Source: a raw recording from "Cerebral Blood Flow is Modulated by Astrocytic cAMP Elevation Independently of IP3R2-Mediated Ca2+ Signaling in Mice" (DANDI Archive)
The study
The authors ask whether a rise in cAMP in mouse cortical astrocytes, which wrap the brain's blood vessels, changes vessel diameter, and whether this needs calcium release through the IP3 receptor type 2. Many recordings use a light-activated cyclase (bPAC) to raise cAMP; startle and whisker stimulation serve as comparisons.

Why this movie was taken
It is one of several startle-session recordings, made to follow the astrocyte cAMP signal in awake mice. Female Mlc1-PinkFlamindo mouse, 22 weeks, awake; cortex of both hemispheres from above, one-photon macroscope. Pink Flamindo in astrocytes brightens as cAMP rises; vessels are dark and single cells are not resolved. Left: fluorescence, fixed contrast. Right: smoothed change from the first 16 s (mid-grey none, white +2.9%, black -2.9%). Blood volume, including in large venous sinuses, movement and bleaching also alter brightness; bleaching is not corrected, small sideways shifts are. The clip is an excerpt (raw frames 601-1200 of 7440), four raw frames averaged per frame, 0.8 s apart, 0 to 119.2 s. Startle times are not stored; one probably falls near 24 s, inferred from other recordings in the series. Scale not recorded; the view may be rotated or mirrored.

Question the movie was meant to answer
Does brightness change over the cortex in a startle session, when and where, and could any change reflect cAMP or something else?

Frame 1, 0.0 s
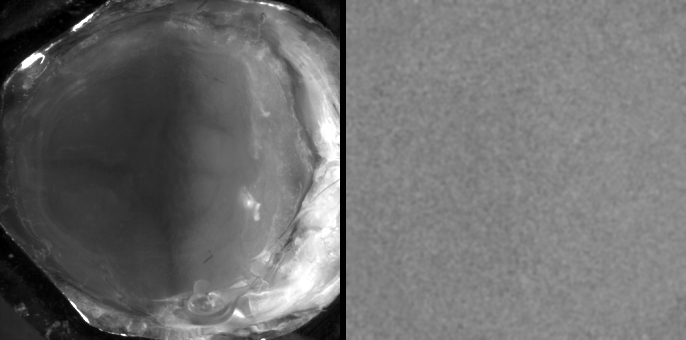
The astrocytes of both cortical hemispheres are at their resting state here, as far as this frame can show. Their fine processes wrap synapses, and their endfeet ensheathe the brain's vessels, so they can link arousal to blood flow. In other work, noradrenaline released by locus coeruleus axons raises astrocyte cAMP through beta-adrenergic receptors, peaking only after some 30 s of sustained release, while alpha1 receptors drive faster calcium rises; startling air puffs evoked the calcium but no detectable cAMP rise (PMC6981284). Pink Flamindo reports only the cAMP arm, as the pooled glow of many unresolved astrocytes.

Blood absorbs this light. The tissue is mirror-symmetric about one dark branch, which is therefore probably the superior sagittal sinus, with a hemisphere on each side. Where this branch ends, a broad darker zone crosses the midline, and beyond it lies brighter tissue with thin dark vessels, possibly midbrain or cerebellum. Uneven illumination, expression or window clarity could explain that step, so it does not show higher cAMP. The very bright rim is probably tissue and cement outside the brain.

The change map is almost uniformly mid-grey, with only fine noise, so no region departs clearly from the 16 s reference, which includes this frame. A startle would test whether cAMP rises broadly, and whether blood volume changes first or masks it.

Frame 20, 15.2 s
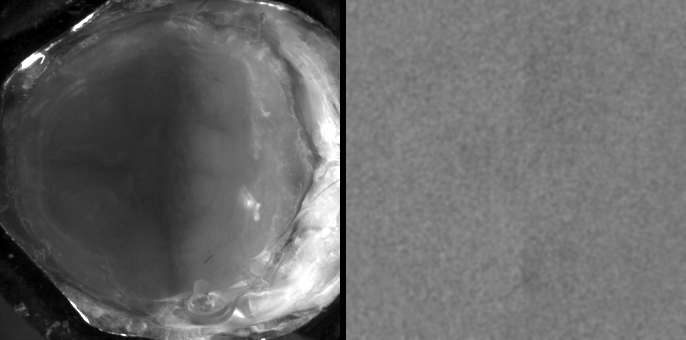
The large veins probably emptied briefly and then overfilled, while astrocyte cAMP shows no lasting rise. At 8.0 s three sites brighten: one on the midline at the end of the presumed sagittal sinus, by about 1.2%, and one far out on each side, at the margin of the brighter tissue. They are absent at 6.4 s and gone by 9.6 s. Less blood would absorb less light and unmask the fluorescence beneath. From 10.4 to 11.2 s the whole field then sits 0.2 to 0.5% below reference, deepest at the same sites and in the tissue beyond the sinus, and it recovers by about 14 s, as refilling would make it.

An awake mouse that moves or braces can shift venous blood within seconds, and faint rim edges at 7.2 s show a slight movement, so tilt or defocus could contribute. In other work, locomotion empties large draining and meningeal veins within about a second, before blood rises in the cortex (PMC11931294). A noradrenaline-driven cAMP rise should build over tens of seconds, so these brief patches fit it poorly. They also precede the probable startle. The slight overall dimming since the start could be bleaching or more blood, and does not establish a cAMP fall.

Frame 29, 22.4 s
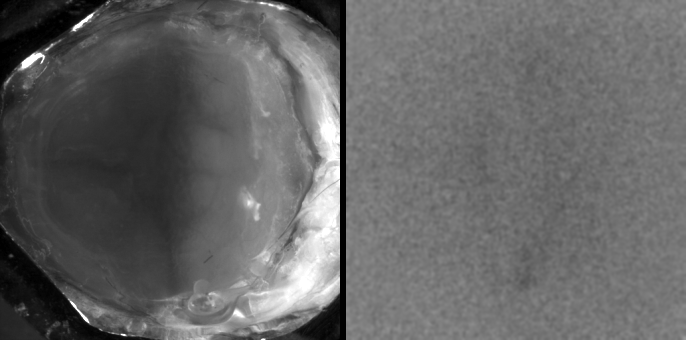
The brain's veins probably hold slightly more blood than at the start, while astrocyte cAMP still shows no rise before the probable startle. From about 16 s the field dims slowly. By 22.4 s the midline site at the end of the presumed sagittal sinus and the two lateral sites are 0.5 to 0.6% below reference, as is the tissue beyond, while the cortex on both sides is only about 0.3% below. These three places brightened near 8 s, which favours shifting venous volume over a local cAMP fall. The reference includes that brightening, which exaggerates the darkening slightly.

The rim outside the brain dims about as much as the cortex, so the cortical share is probably bleaching or lamp drift. At 16.0 to 16.8 s a thin bright edge lies along the step beside one darker lateral site, so a small brain movement probably contributes there. Either could hide a small cAMP change.

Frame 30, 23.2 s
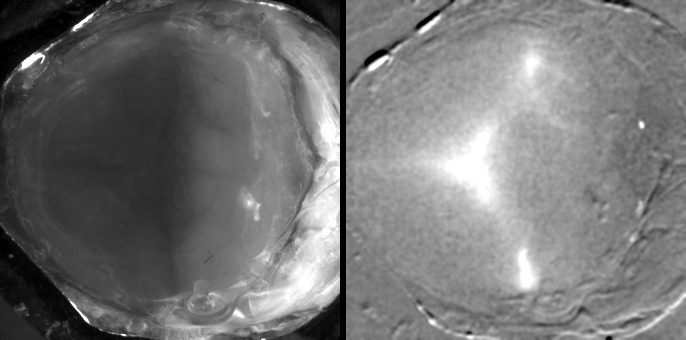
The startled or moving mouse has probably just emptied its large dural veins, a change too fast and too patterned to read as astrocyte cAMP. Within one 0.8 s frame the midline site rises to about 4% above reference as a three-armed patch, and both lateral sites to about 3%. One arm follows the presumed sagittal sinus, and the other two point symmetrically toward the lateral sites. The patch is therefore probably the venous confluence, and the arms the two transverse sinuses. These are the places that brightened near 8 s, now more strongly, so the same venous emptying probably recurs.

Paired light and dark edges along the rim show that the head or preparation moved. In other work, locomotion lowers blood in large draining and meningeal veins within about a second (PMC11931294), so constriction or pressure in a bracing animal could do this, though tilt or defocus may add to the signal. The timing fits the inferred startle but cannot separate it from spontaneous movement. Both hemispheres brighten mildly too, by about 1% from the frame before; this could also be less blood, and a cAMP rise should build and outlast it.

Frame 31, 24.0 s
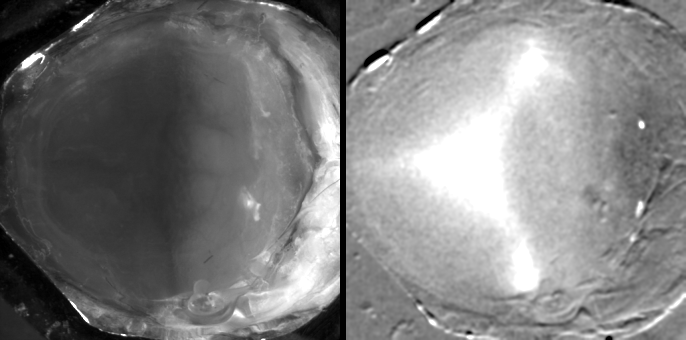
The displacement of blood is probably deepening in the same places rather than spreading to new ones, still too fast for astrocyte cAMP. In 0.8 s the presumed confluence rises from about 4 to over 7% above reference, judged from the fluorescence itself because the change map saturates at 2.9%, and the lateral ends of the presumed transverse sinuses rise from about 3 to 5%. The pattern keeps nearly the same proportions, so the broad white triangle is mostly the same patch clipped by the display, not a front of emptying.

Both hemispheres now stand 1.6 to 1.7% above reference, and the near part of the tissue beyond the fork 1.4%, while its far margin stays near reference. Light from the unmasked sinuses may scatter into this tissue, or small surface vessels or a film of fluid under the window may also be squeezed. The head has moved far too little for a sideways shift to explain this, but tilt or defocus could contribute.

Noradrenaline would be expected to act on both hemispheres, but not within a second. A small cAMP rise could be starting beneath this, but only a signal outlasting the blood change would reveal it.

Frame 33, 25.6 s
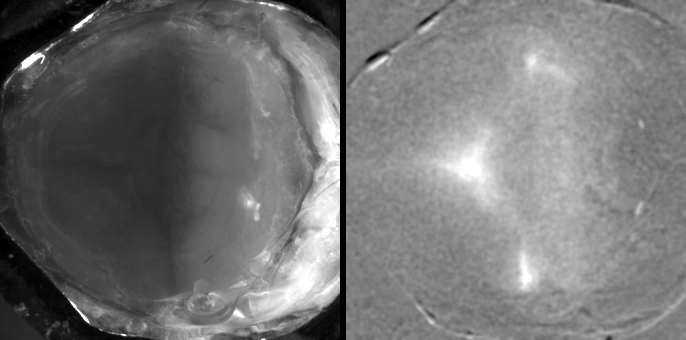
Blood is probably flowing back into the sinuses and the cortex together. Over 1.6 s the presumed confluence falls from over 7 to about 3.5% above reference, the lateral sinus ends from about 5 to between 2 and 3%, and both hemispheres from about 1.6 to 0.4%. The white triangle seems to shrink inward, but the patch keeps its width as it fades, so this is a clipped signal dropping below its limit rather than refilling from the margins. The rim edges also weaken, so the head or preparation is settling, and a return from tilt or defocus could contribute.

Astrocytes clear cAMP through phosphodiesterases, which would be expected to take much longer, so such a rapid reversal argues further against a cAMP peak. The near tissue beyond the fork recovers least, holding a faint, broad brightening of about 1%. Incomplete refilling could explain it, and only its persistence would make an early cAMP rise plausible.

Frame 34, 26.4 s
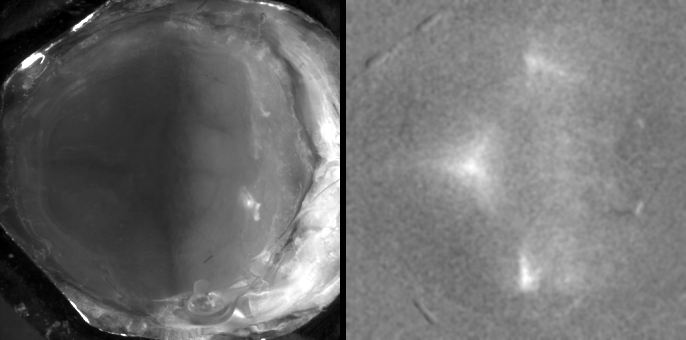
The displaced blood is probably still returning, most at the venous confluence and along the sagittal sinus. In 0.8 s the presumed confluence drops from about 3.5 to 2.5% above reference and its three arms fade. The lateral ends of the presumed transverse sinuses change less, so refilling there may lag, or those spots may still be slightly compressed. The cortex on both sides is already back at its reference level.

The paired rim edges have nearly vanished, so the head or preparation is almost back in its reference position while the patches remain. Sideways displacement alone therefore cannot explain them. Slow refilling of vessels or a fluid film fits better, though residual tilt or defocus remains possible.

The faint brightening in the tissue beyond the fork persists at about 0.7%, including a diffuse patch beside one sinus end. An early astrocyte cAMP rise could contribute, but the brightening is weak, uneven and still overlaps the blood recovery, so incomplete refilling explains it equally well.

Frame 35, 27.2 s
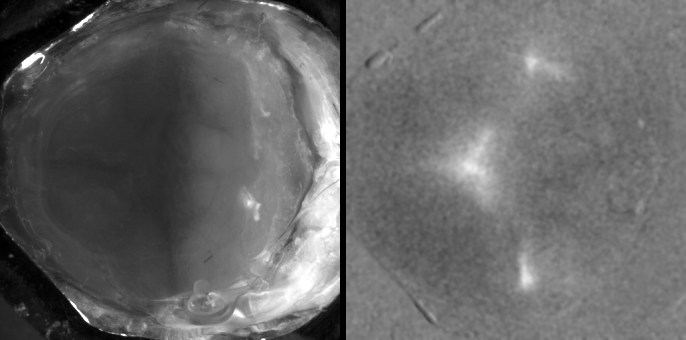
Blood volume is probably now rising across the cortex and the tissue beyond the fork while the three emptied sites stay partly emptied. In 0.8 s both hemispheres fall to 0.4 to 0.6% below reference, and the tissue beyond the fork drops by about 1% to just below it. Its faint brightening did not outlast the blood recovery, so the early cAMP rise I left open there loses its support. A small rise could still be masked by the extra blood.

The extra blood could be refilling that overshoots, or arteriole dilation. In other work, blood rises in cortical vessels from about 2 s after locomotion begins, following the emptying of the draining veins (PMC11931294). A cAMP fall this fast and broad is less likely.

The presumed confluence loses little, from about 2.5 to 2.2%, so it and both sinus ends stand out more sharply against the darker tissue, and refilling there has slowed. Paired rim edges have returned, so a small new movement may have renewed the local squeeze, with tilt or defocus possibly contributing.

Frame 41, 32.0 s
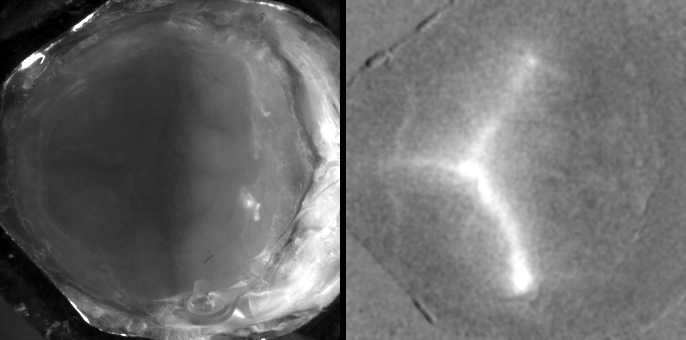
The presumed venous sinuses are probably changing their blood content, while astrocyte cAMP shows no clear broad rise. From 28.0 to 29.6 s the tissue beyond the fork darkens to 0.7 to 0.9% below reference, and thin dark branches appear in it. Surface vessels there are probably carrying more blood, which fits dilation after arousal. This fades by 32.0 s, as the blurred patch narrows into a continuous Y that brightens gradually, reaching saturation at the junction and along one arm.

The Y has its stem on the presumed sagittal sinus and its two arms nearly symmetrical about it, which strengthens the reading of a confluence with two transverse sinuses. The cortex on both sides returns from slightly below reference to reference over the same seconds.

The sinuses may hold less blood or, as a guess, better-oxygenated blood that absorbs less light. The slow build fits renewed squeezing less well, though persistent rim edges allow some movement. A cAMP rise confined to sinuses is unlikely, but a small one could contribute to the surrounding recovery.

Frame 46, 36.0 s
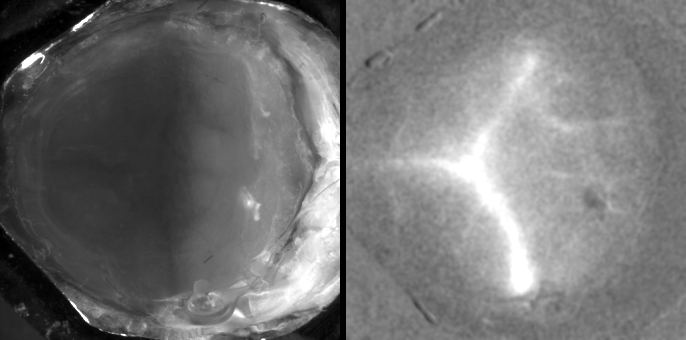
The vessels beyond the fork are probably now losing blood, or carrying better-oxygenated blood, and an astrocyte cAMP rise may be adding to the signal around them. From about 33.6 s, thin branches there become brighter than the surrounding tissue and persist. The clearest lies where a dark branch lay at 28.8 to 29.6 s, so it is probably the same vessel, which fits early filling followed by draining or faster, better-oxygenated flow.

The presumed sinus Y stays bright but fluctuates, strengthening at 32.8 s, thinning by 34.4 to 35.2 s, then broadening again at 36.0 s. Swings this quick suggest blood or pressure rather than cAMP.

The tissue also lightens unevenly, to about 1% above reference beyond the fork and 0.4 to 0.5% in both hemispheres by 36.0 s, while the margins lag. A build-up some 12 s after the probable startle is compatible with cAMP, but less blood absorption would look similar. A bright fleck in this tissue changes little while its surroundings rise, so it stands out dark and is probably not indicator-bearing tissue. If the arms are transverse sinuses, the tissue beyond them may be midbrain or cerebellum rather than cortex.

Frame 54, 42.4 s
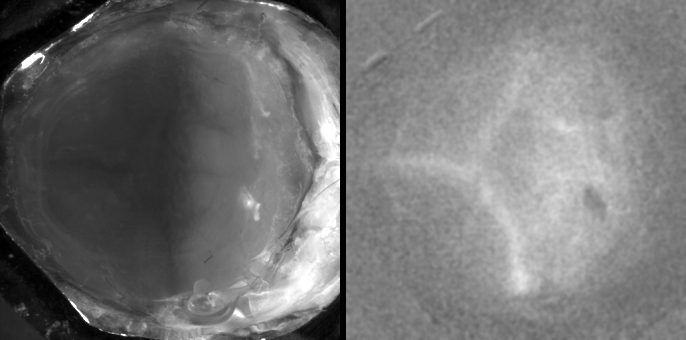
The sinuses are probably regaining their usual blood volume or oxygenation, while a slower signal emerges in the tissue, the first reasonable candidate for an astrocyte cAMP rise. The presumed sinus Y loses most of its saturation between 36.8 and 38.4 s, then fades more slowly, one transverse arm lasting longer than the other. The tissue beyond the fork meanwhile lightens diffusely, reaching about 1.5% above reference by 41.6 to 42.4 s, just as the Y weakens, so the two signals separate in time.

A gradual rise some 18 s after the probable startle, against any bleaching, fits noradrenaline-driven cAMP. Draining of small vessels after earlier dilation would look similar, and one thin branch still stands out brightly. The rise is also uneven: weaker just inside the fork, and only about 0.4% in both hemispheres beside the stem, although this small cortical rise is bilateral and has held since about 36 s.

The bright fleck rises far less than the tissue around it and so still stands out dark, as expected if it carries little indicator.

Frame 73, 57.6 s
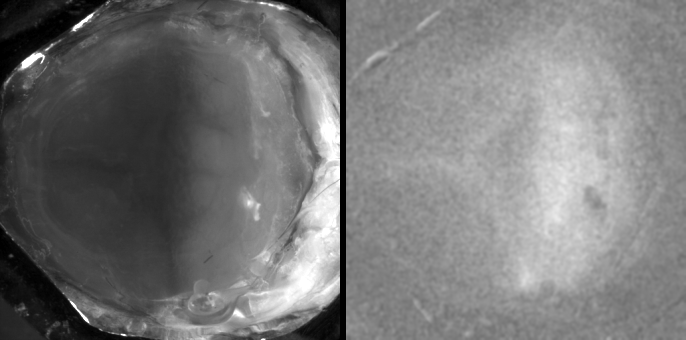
The tissue beyond the fork is holding a brightening that has largely separated from the sinus signal, so an astrocyte cAMP rise remains plausible there. The sinuses did not recover smoothly. The presumed Y strengthens again at 44.8 s with stronger rim edges, nearly vanishes by 47.2 s, returns faintly at 49.6 s, then fades except at the end of one arm. The tissue also dips at 47.2 s and rebounds, so quick changes in blood or brain position still ride on any slower signal.

From 49.6 to 57.6 s the brightening holds at about 1.9% above reference, some 25 to 34 s after the probable startle and against any bleaching, as a band across the midline. Its fairly straight border follows the edge of the brighter tissue. Both hemispheres beside the stem also hold a weaker rise of about 0.5 to 0.6%, so the response is strongest beyond the fork but not confined to it. The rim outside the brain rises by a few tenths of a percent too, so scattered light or a shared drift may supply part of the cortical rise. Noradrenaline could raise astrocyte cAMP on this timescale, but lasting loss of blood could also contribute. The tissue stays too still for displacement across the border to explain the band.

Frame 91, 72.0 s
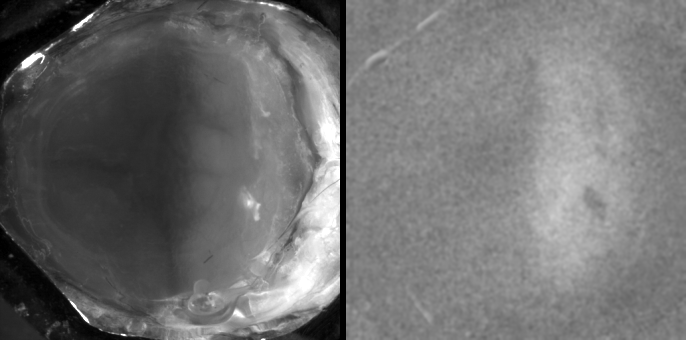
The tissue beyond the fork is slowly losing its brightening, while brief changes in blood or brain position still ride on top. The presumed sinus Y returns faintly at 60.0 s and again at 69.6 s, each time with stronger rim edges and a brighter arm end, and the tissue brightens with it. The second flare starts from a lower level but is the larger step, and it is gone within 0.8 s, which fits small movements that shift venous blood or tilt the brain.

Between these swings the band falls from about 1.9 to 1.1% above reference, yet it is still present at 72.0 s when the Y is absent. A decline some 35 to 48 s after the probable startle fits phosphodiesterases clearing astrocyte cAMP, but returning blood or bleaching would also lower it. The cortex on both sides of the stem falls in step, from about 0.5 to 0.6% to 0.1 to 0.2%, and the confluence ends at reference. The cortex therefore shared the slow rise and fall at lower amplitude. Because band and cortex also follow movement, the cAMP share is less certain than I implied at 57.6 s.

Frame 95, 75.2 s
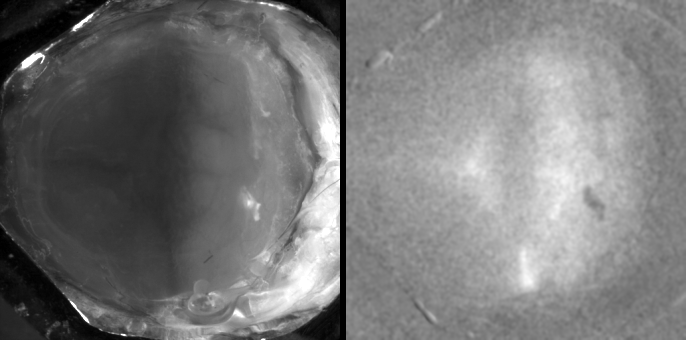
A new movement or arousal episode is probably shifting blood out of the sinuses and surface vessels, and it interrupts the slow decline I described at 72.0 s. In one 0.8 s step to 73.6 s, the tissue beyond the fork gains about 0.5%, the ends of both presumed transverse sinuses light up, and the confluence and the cortex on both sides lighten diffusely. The signal holds at 74.4 s, then at 75.2 s one arm end strengthens and the confluence sharpens into a distinct patch of about 2%. The rim edges change at 74.4 s and faint outlines appear around the window, so the head or brain moved, and tilt or defocus may contribute.

Steps within 0.8 s fit changes in blood or pressure, not astrocyte cAMP. Because the band joins in as quickly as the sinuses, such changes can reproduce much of its pattern, which weakens my reading of its earlier decline as cAMP clearance. Another startle or spontaneous movement could be the trigger. Any new cAMP rise would need to outlast the sinus signal.

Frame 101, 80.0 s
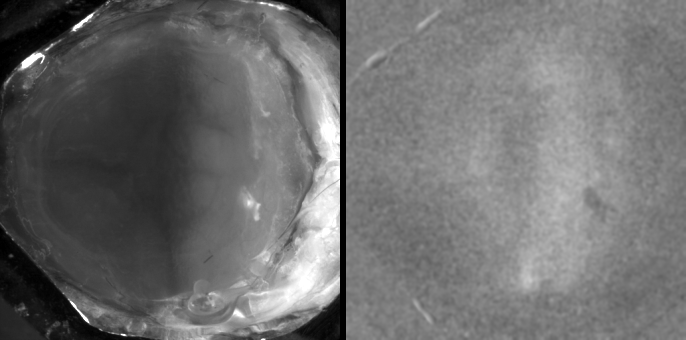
Blood is probably filling the tissue beyond the fork and the cortex again, the same broad dip that followed the earlier sinus surges, and far too fast for astrocyte cAMP clearance. The tissue band strengthens from 75.2 to 76.8 s, to about 2.3% above reference, and stays bright until 78.4 s, while the presumed confluence weakens at 76.8 s, returns at 77.6 s and weakens again. Swings this quick fit pulses of venous pressure or small movements.

From 78.4 to 80.0 s the band drops by more than half, to below 1%, and the cortex on both sides of the stem falls to about reference. A similar broad darkening came at 27.2 s, also a few seconds after the sinuses brightened, so delayed refilling or arousal-driven dilation probably recurs. The rim edges persist, so simple resettling of the head is less likely.

The band remained strong through the confluence's dips yet still collapsed, so outlasting the sinus signal, my test at 75.2 s, is not enough to identify cAMP. A small rise could remain beneath the extra blood.

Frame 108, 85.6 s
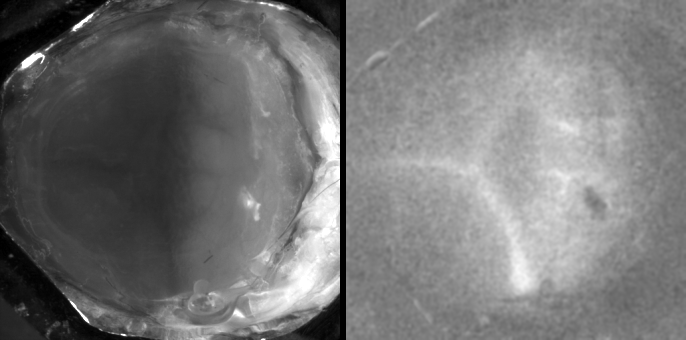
The sinus and its tributaries are probably clearing deoxygenated blood, or holding less blood, in the next stage of a repeated vascular response. After the dip bottoms out near 80.8 to 81.6 s, a faint curve appears along the presumed sagittal stem and one transverse arm, then sharpens and brightens to 85.6 s. Thin branches beyond the fork follow from about 84.0 s, lying near faint dark vessels in the fluorescence. This order of broad darkening, sinus, then branches also occurred at 27 to 36 s.

Rim edges weaken slightly as the curve grows, so renewed sideways movement explains it poorly. Dilation followed by faster, better-oxygenated drainage fits, as a guess.

The tissue beyond the fork also brightens over several seconds, from about 0.5 to 1.6% above reference, about 10 s after the episode began, and the cortex lightens equally on both sides, to about 0.5 to 0.6%. A bilateral rise is what astrocyte cAMP would be expected to give, so it could contribute. However, the brightening rises together with the vessels, and light from them could scatter into the tissue.

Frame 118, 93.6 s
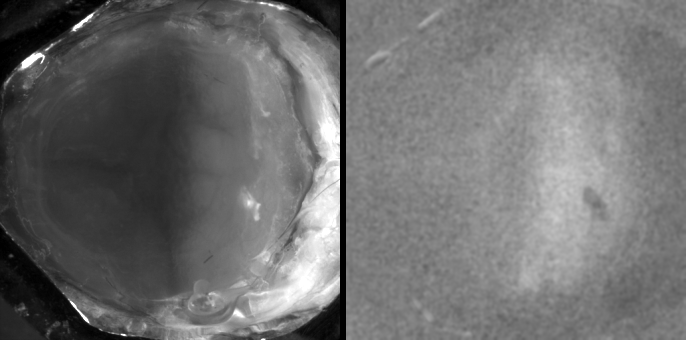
The sinuses and surface vessels are probably returning to their usual blood volume or oxygenation, leaving a slower tissue signal that is again a candidate for astrocyte cAMP. The presumed sinus Y fades steadily from its peak at 85.6 to 86.4 s until 89.6 s. Its junction and one arm end partly recover at 91.2 s, and the Y is gone by 93.6 s. The thin branches beyond the fork outlast most of it but dissolve into the diffuse band.

The band persists at 1.2 to 1.7% above reference some 20 s after this episode began, as it did after the probable startle. That repeated order fits cAMP lagging the vascular response, but slow small-vessel draining would repeat too. The cortex on both sides of the stem falls from about 0.5% to about 0.1%, so its smaller rise does not last as well as the band.

The tissue has stayed far too still for displacement to produce the band. Because the band's border matches the fluorescence step, uneven indicator expression or optical clarity could shape it.

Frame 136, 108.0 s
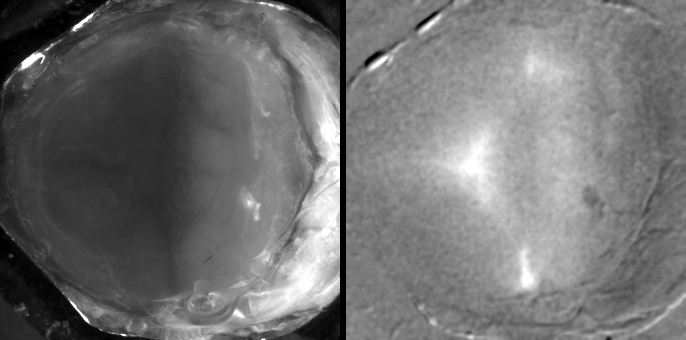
The sinuses are probably losing blood or carrying better-oxygenated blood again, while the separate tissue signal beyond the fork, the candidate for astrocyte cAMP, swings rather than decaying smoothly. The band weakens to about 1.0% above reference by 96.0 s, rebounds to 1.6% at 99.2 s as the presumed confluence and one arm end reappear, peaks again at 1.8% at 104.0 s, and falls to 1.0% by 106.4 s. The confluence strengthens by 103.2 s and persists at 105.6 s when the rim edges are weak, so displacement alone does not explain it. By 108.0 s it is near saturation, both arm ends are bright, and strong rim edges and window outlines show movement, which probably renews venous squeezing, with tilt or defocus contributing.

The band joins this last surge at first, jumping by about 0.5% at 107.2 s, then dims at 108.0 s while the sinuses keep brightening, so it is not simply a spillover of the sinus signal. Changes this quick suggest blood more than cAMP clearance, although a slower cAMP share could lie beneath. The cortex on both sides rises and falls by a few tenths of a percent with the band.

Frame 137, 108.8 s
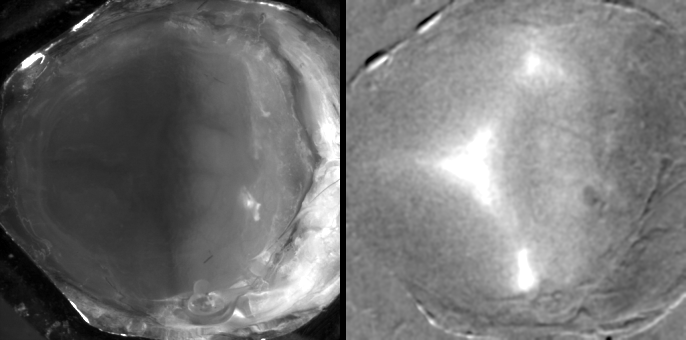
The animal is probably squeezing blood out of the venous confluence again, in a smaller repeat of the surge at 24.0 s. Within 0.8 s the presumed confluence rises from about 3.2 to 4.4% above reference, judged from the fluorescence because the map saturates, and both arm ends strengthen. The larger white triangle, with its points along the stem and both transverse arms, is mostly this same patch passing the display limit. The strong rim edges persist, so bracing or another startle could be the trigger, and tilt or defocus may add to the signal.

The tissue beyond the fork does the opposite, dimming by 0.1 to 0.2% to about 1%, and a faint dark line, probably a small vessel, appears there. Blood may be shifting into these vessels as the sinuses empty, which could also hide any remaining astrocyte cAMP signal. A drop this quick is unlikely to be cAMP clearance. The cortex beside the stem lightens only slightly, by about 0.1%, unlike its clear rise at 24.0 s.

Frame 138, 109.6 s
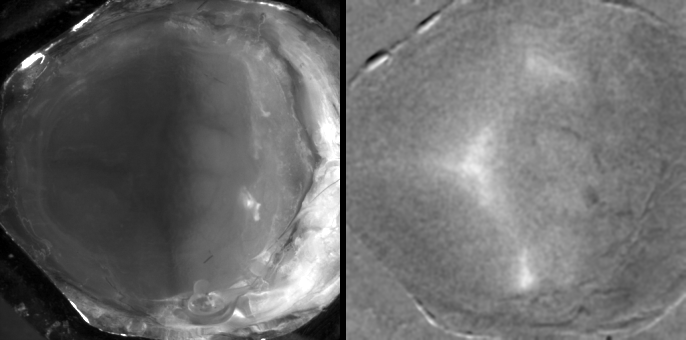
Blood is probably flowing back into the venous confluence, so the surge reverses almost as fast as it came and far too fast for astrocyte cAMP clearance. In 0.8 s the saturated triangle at the presumed sinus junction collapses to a soft Y with no saturated core. One arm end fades to a faint streak along its transverse arm, while the other stays brighter, so the sinuses do not refill evenly. The rim and window outlines soften but remain, which suggests the movement is easing, with a partial return from tilt or defocus possibly contributing.

The tissue beyond the fork and the cortex beside the stem also darken to near or slightly below reference. A short, curved dark vessel stands out beyond the fork, resembling the dark branches at 28.0 to 29.6 s. Refilling or arousal-driven dilation could therefore be adding blood there again. The earlier tissue band is almost gone, but its last loss looks vascular, and extra blood could hide residual cAMP.

